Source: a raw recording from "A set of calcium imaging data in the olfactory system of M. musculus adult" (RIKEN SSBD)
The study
In vivo two-photon GCaMP imaging of the adult mouse olfactory system, from sensory neurons to mitral/tufted cells, comparing activity during nasal airflow (natural, artificial sniffing or continuous) and during odors at several dilutions.

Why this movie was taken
It is one trial of a series pairing two odors (acetophenone 1:100, guaiacol 1:1000) with periodic or continuous airflow. This trial is acetophenone with periodic airflow, one artificial sniff per 0.6 s; odor and airflow are inferred from file labels (airflow also from the series' signals). The GCaMP variant is not recorded; the target is mitral/tufted cells, probably dendrites in glomeruli (inferred). Both panels show the same 509 x 24 µm strip, 0.66 µm per displayed pixel. Top: fluorescence (gray). Bottom: dF/F against the mean of 47-52 s, blurred 4 µm, detector offset not subtracted: black no change, red +30%, yellow +80%, white +150% or more, blue -25%, cyan -50%. 207 frames, 0.106 s apart, each averaging 3 scans, cover 47.0-68.8 s of a 76 s recording. Odor onset is not recorded; about 54 s is inferred from other trials; offset is unknown. No motion or bleaching correction, so drift can mimic signal.

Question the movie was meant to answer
Does fluorescence change along the strip during periodic airflow and around the odor, and if so where, when and in which direction?

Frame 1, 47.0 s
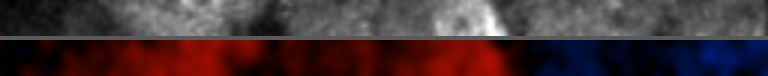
The strip probably crosses several olfactory bulb glomeruli, where mitral and tufted cells spread their apical dendritic tufts to receive input from sensory axons. In mice generally, each glomerulus collects axons carrying one odorant receptor type, so neighbours can respond differently to the same odor. Glutamate from those axons depolarizes the tufts, calcium enters and GCaMP brightens, while periglomerular and other interneurons can restrain both the axon terminals and the tufts. Sensory neurons can also respond to airflow pressure, so sniffing alone may drive the circuit. The experiment asks how a 0.6 s sniff rhythm shapes activity before and during acetophenone.

The dendrites appear here as patches of finely mottled neuropil separated by darker gaps, probably glomerular borders or vessels. The brightest patch has a sharp edge and a small dark core, perhaps an unlabelled cell or vessel; its brightness may reflect expression as much as calcium.

The system is in its inferred pre-odor state but is not uniform: the brightest patch and the broad patch across the dark gap sit roughly 15-20% above their own 47-52 s means, whereas tissue beyond the sharp edge is slightly below. Glomeruli may therefore be at different sniff phases, though one frame cannot exclude slow spontaneous activity or drift.

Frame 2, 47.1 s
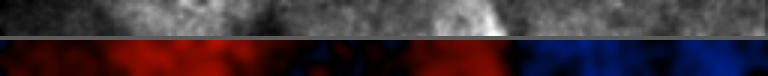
The tufts between the dark gap and the brightest patch have probably begun losing calcium, since their signal falls from about 10% above the 47-52 s mean to roughly that mean. The brightest patch also eases but stays elevated, and the neuropil just past its sharp edge sinks further below its mean. The broad patch across the gap holds its level. This frame covers only about a sixth of a sniff cycle, so the simplest guess is that sensory input from the last sniff is fading and calcium is being cleared in some glomeruli while others are still being driven.

The unevenness argues against a simple change in overall brightness, and the mottled texture stays in place, so a large sideways shift is unlikely. A small shift in depth could still contribute. The step is small enough to be frame-to-frame noise; it will count as sniff-locked only if it returns about every 0.6 s.

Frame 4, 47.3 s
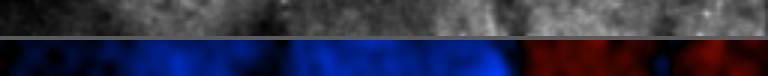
The glomerular tufts have swapped states. The middle patch falls first, below its 47-52 s mean by 47.2 s, and the brightest patch and the broad patch across the dark gap follow, going from about 15% above their means to about 10-15% below by 47.3 s. The neuropil past the sharp edge climbs meanwhile from about 10% below its mean to about 10% above. This continues the earlier decline, so that step now looks less like noise.

Two groups of glomeruli are probably at opposite sniff phases: calcium is being cleared from one while the other receives later input or is released from inhibition. In other studies, tufted cells often fire earlier in a sniff than mitral cells (PMC7378796), and glomeruli differ in latency.

The borders stay in place, arguing against sideways drift, but small bright spots sharpening in the rising tissue could reflect a tilt in depth, perhaps from breathing. Repetition at 0.6 s would support sniff locking, unless movement shares that rhythm.

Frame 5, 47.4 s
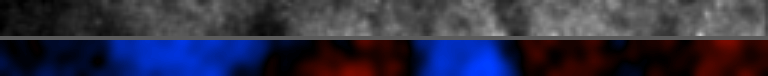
The middle patch of tufts has probably received a new burst of input: it jumps from about 15% below its 47-52 s mean to about 5% above in one 0.1 s step. Glutamate from sensory axons arriving with a new sniff would open calcium entry this quickly, whereas clearance took longer. The adjoining brightest patch stays about 20% below its mean, and the broad patch across the dark gap sinks to a similar level. The neuropil past the sharp edge remains slightly raised but has stopped climbing.

The middle patch was first to fall and is now first to recover, so the two-group picture was too simple: at least three timings are present. The brightest patch may lag because of its receptor type, its mix of tufted and mitral dendrites, or local inhibition.

The abrupt limit between rising and low patches suggests a glomerular border, which favours neural activity over uniform movement, although a depth shift is not excluded. Repetition is still needed to show sniff locking.

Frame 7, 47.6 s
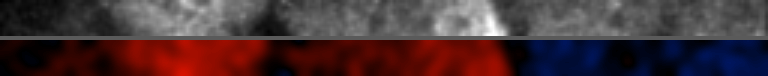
The sniff-driven wave of dendritic calcium has now probably spread from the middle glomerular patch to its slower neighbours. Within one 0.1 s step, the brightest patch and the broad patch across the dark gap go from about 20% below their 47-52 s means to slightly above, then reach roughly 20% above. The middle patch leads again, peaking at 47.5 s and already easing as they climb. Neuropil past the sharp edge sinks to slightly below its mean.

This arrangement closely resembles 47.0 s, one 0.6 s sniff earlier, with the middle patch intermediate both times. That first return supports sniff locking, although one cycle is not proof and movement at the same rhythm remains possible. The lows are measured against a cycle-averaged mean, so they may be troughs between bursts rather than inhibition below rest. The staggered rises probably reflect different input latencies or tufted-mitral mixes; the opposed tissue could be responding later or be held down by interneurons.

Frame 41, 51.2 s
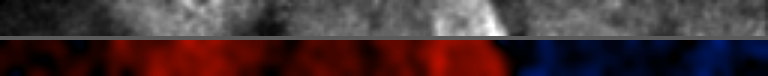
The glomerular tufts have settled into a steady, rhythm-locked calcium cycle. Six sniffs after 47.6 s, the brightest patch and the broad patch across the dark gap are again roughly 15-20% above their 47-52 s means, the middle patch less so, and the neuropil past the sharp edge slightly below. The order also persists: the middle patch falls and recovers about 0.1 s before its neighbours, while the opposed neuropil is high when they are low. This makes chance fluctuation unlikely and shows no clear build-up or adaptation over these seconds before the inferred odor onset.

The brightest patch takes about 0.4 s to fall but only about 0.2 s to recover, which fits brief sensory input followed by slower calcium clearance and GCaMP decay. Airflow pressure probably supplies that input, although traces of odor in the air could contribute. The small bright spots in the opposed neuropil return at its high phase, so rhythmic movement in depth remains possible there; late input or periodic inhibition could equally explain its timing.

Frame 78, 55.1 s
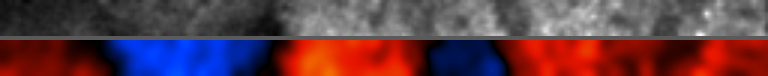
Acetophenone has probably now reached the nose, because the glomeruli no longer share one airflow rhythm but respond separately. The middle patch's tufts surge within about 0.2 s, from just below their 47-52 s mean at 54.4 s to about 80% above it at 54.6 s. They fall to about 20% above over the next 0.3 s, and the following burst reaches only about 35% by 55.1 s. The dim tissue at the far end beyond the broad patch surges at the same moment but then declines without a clear second burst. This fits strong sensory input on the first odor-laden sniff, with a weaker response to the next because of adaptation, inhibition or failing sensory spikes.

The broad patch loses its upstroke: it stays below its mean all cycle, no higher than about 5% below and about 20% below at 55.1 s, a trough little deeper than before. Interneuron-mediated inhibition is likely, though weaker sensory input is possible. The brightest patch keeps cycling, so suppression is selective.

The neuropil past the sharp edge should not have been treated as one unit: its far part rises at 54.9 s, its near part mainly at 55.1 s. These late, separately bounded rises favour distinct glomerular latencies over common movement, although drift could still add to the lasting changes.

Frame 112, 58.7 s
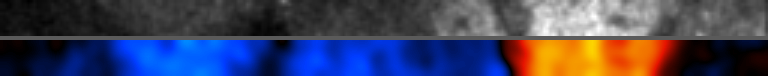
The odor response has shifted between glomeruli: the middle patch's tufts have lost their strong activation, while the near neuropil past the sharp edge is now the most active. The middle patch falls from about 35% above its 47-52 s mean at 55.1 s to its mean by 55.6 s, and then to about 20% below with almost no sniff rhythm left. The dim far-end tissue returns roughly to its mean, and the broad patch sinks further, to 20-30% below with about a quarter of its former rhythm.

The near neuropil builds over three sniffs, peaking about 80% above its mean at 56.3 and 57.0 s, and has already begun to decline: its bursts now reach about 65% from troughs of about 25%. It still peaks late in the cycle, while the brightest patch cycles nearly oppositely around its own mean. Calcium has probably accumulated across sniffs there, with each new burst arriving before clearance is complete. The far neuropil gives only a few dwindling bursts, strengthening the case for separate glomeruli.

The middle patch's loss could reflect interneuron inhibition or receptor adaptation. In other mice, strong odors made the most sensitive glomeruli burst and then fall below baseline because their sensory neurons stopped firing, probably by depolarization block (PMC11633753). The near patch is probably a slow odor response rather than rebound after offset, since guaiacol trials of this series stay odor-driven past this time. Stable borders and dark cores make focus drift a poor explanation.

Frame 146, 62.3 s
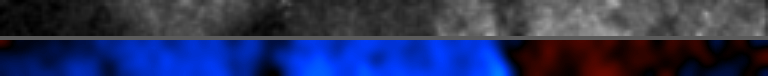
The circuit is partly returning to its airflow rhythm, probably because acetophenone has ended. Guaiacol trials of this series lose their odor-driven bursts after about 60.5 s, and here several glomeruli change together within the next sniff. The broad patch's tufts, held 20-30% below their 47-52 s mean, begin cycling again at 60.8 s and by 62.0 s swing from about 20% below to 5% above. Their input has probably recovered, or interneuron inhibition has eased.

The near neuropil first loses its troughs, staying about 60-70% above its mean from 60.5 to 61.2 s, as if drive outlasts the odor or rhythmic inhibition has lapsed. It then drops in two steps, to about 35% by 61.4 s and about 5% by 62.0 s, and remains nearly flat, although the far neuropil keeps its usual late rhythm. Sensory drive has probably stopped while calcium is cleared, or inhibition has cut it off.

The middle patch stays about 25% below its mean with almost no rhythm, suggesting lasting inhibition or reduced sensory input. The neighbouring brightest patch keeps cycling but drops abruptly at 60.8 s, its peaks falling from nearly 20% above its mean to about the mean and its troughs reaching almost 30% below. Bleaching would not begin within one sniff, so this glomerulus has probably lost some odor-driven input or gained inhibition.

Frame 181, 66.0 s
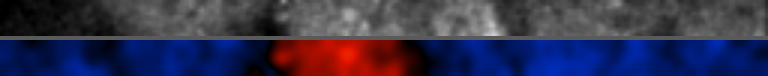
The middle patch's tufts have come out of their long suppression and build up sniff by sniff, bursting later in the cycle than before. A first small rise at 63.4 s stays below their 47-52 s mean; the next bursts reach about 10%, 25% and 50% above it, and the latest jumps from about the mean to 50% above within 0.1 s, peaking near 70% at 65.8 s and leaving about 20% at 66.0 s. This patch used to peak about 0.1 s before the brightest patch; it now peaks about 0.2 s after it. In other mice, glomeruli silenced by a strong odor showed a delayed rebound after it ended, as sensory neurons probably left depolarization block (PMC11633753). That would fit here; rebound after inhibition, with interneurons still delaying each burst, is another guess.

The broad and brightest patches regain full cycles over several sniffs, from roughly 10-20% below to 20% above their means. The near neuropil instead sinks to about 15% below by about 64 s and loses nearly all rhythm, suggesting inhibition or lost input. The far neuropil also sits lower but keeps a reduced late rhythm, about 4 to 14% below its mean. Their steady texture beside so local a burst argues against common movement.

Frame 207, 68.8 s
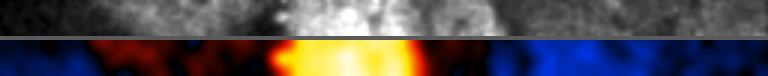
The middle patch's tufts are still escalating, though by smaller steps: each sniff now drives them to about 100-110% above their 47-52 s mean, against about 70% near 65.8 s. Calcium rises in about 0.2 s and clears over about 0.4 s, but only to 20-25% above the mean at 68.6 s before the next burst, so some carries over between sniffs. A small structure beside the dark gap, perhaps a small cell body or thick dendrite, stays near 45% at that trough yet peaks lower than the tufts around it, suggesting slower clearance or more tonic firing.

This growth over many sniffs fits poorly with brief rebound from inhibition. Stronger sensory drive or lasting disinhibition seems likelier: in other mice, sensory neurons silenced by a strong odor, probably through depolarization block, resumed firing as it cleared (PMC11633753). In a trial of this series with continuous airflow the patch returns only to about its mean, so the late bursts appear to need sniffed air.

The broad and brightest patches again cycle at nearly their pre-odor size, peaking about 0.1-0.2 s earlier. The near neuropil stays 15-20% below its mean, while the far neuropil keeps its small late rhythm below its mean. The circuit has therefore not returned to its pre-odor pattern when the movie ends.

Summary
Mitral and tufted dendrites, probably in several olfactory bulb glomeruli, receive sensory input that each sniff renews, and local interneurons can restrain them. From 47 to about 54 s, the patches cycled every 0.6 s, roughly 5-20% around their means. The middle patch led, the broad and brightest patches followed by about 0.1 s, and the neuropil past the sharp edge was nearly opposite.

From 54.5 s, probably as acetophenone arrived, this shared pattern split. The middle patch surged to about 80% on the first odor sniff, managed only about 35% on the next, and fell to about 20% below its mean by 58 s. The broad patch was suppressed, while the brightest kept cycling. The near neuropil rose at about 55.1 s, peaked near 80% around 56.3-57.0 s and carried calcium over between sniffs. At about 60.5-60.8 s, probably odor offset, its bursts fused, the broad patch resumed cycling and the brightest dipped. The near neuropil collapsed between 61.2 and 62.0 s and settled at a lasting low by about 64 s. From 63.4 s the middle patch recovered sniff by sniff, bursting late in the cycle and reaching about 110% at 68.8 s. Inhibition, changing sensory drive and disinhibition are my inferences.

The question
Fluorescence does change along the strip, both with airflow and around the inferred odor time. The movie answers where, when and in which direction clearly, but the cause only partly. Frames at 47.0, 47.4 and 51.2 s show the repeating, staggered sniff rhythm, and the kymograph shows it in the near neuropil. From 54.5 s the middle and then near patches rise while the broad patch falls; 62.3 s shows middle-patch suppression, and 68.8 s its late activation beside lowered near neuropil. Other trials of the series strengthen this: a repeat with acetophenone shows nearly the same sequence, guaiacol drives the broad patch instead and not the near one, and the pre-odor rhythm is missing under continuous airflow. The strip also shifts by less than about 1 µm, so drift or bleaching cannot explain the pattern, although depth changes are less well constrained. Odor timing remains inferred, at about 54.5 to 60.5 s, and the unsubtracted offset makes percentages approximate.

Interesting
1. The middle patch is excited, suppressed, then strongly reactivated at a later sniff phase, about 3 s after the probable odor offset. In other mice, strong odors made the most sensitive glomeruli burst, fall below baseline and rebound late; the same silencing appeared in sensory axon terminals and survived blockade of presynaptic inhibition, pointing to depolarization block (PMC11633753). That fits here, though lifted inhibition is possible. The late bursts are absent under continuous airflow. I am confident of the sequence, not the cause. Axon-terminal calcium imaging across dilutions, with timed odor offset and inhibitory blockers, would separate these.

2. The near neuropil loses its troughs from about 60.5 to 61.2 s, then drops within about a second and later stays 15-20% below its pre-odor mean. Drive outlasting the odor, followed by inhibition or sensory adaptation, could explain this. The fusion recurs in the repeat trial, so I am fairly sure of it. Recorded airflow and odor timing with glutamate imaging would test it.

3. Neighbouring patches keep nearly opposite sniff phases before the odor. They may differ in receptor latency, tufted-mitral mix or inhibition. The phase difference is convincing, recurs in other periodic trials and depends on pulsed airflow, so depth motion is an unlikely cause unless the pulses themselves move the tissue. Cell-type-specific GCaMP, a calcium-insensitive reference marker and varied sniff intervals would help; a true latency should stay fixed in milliseconds.

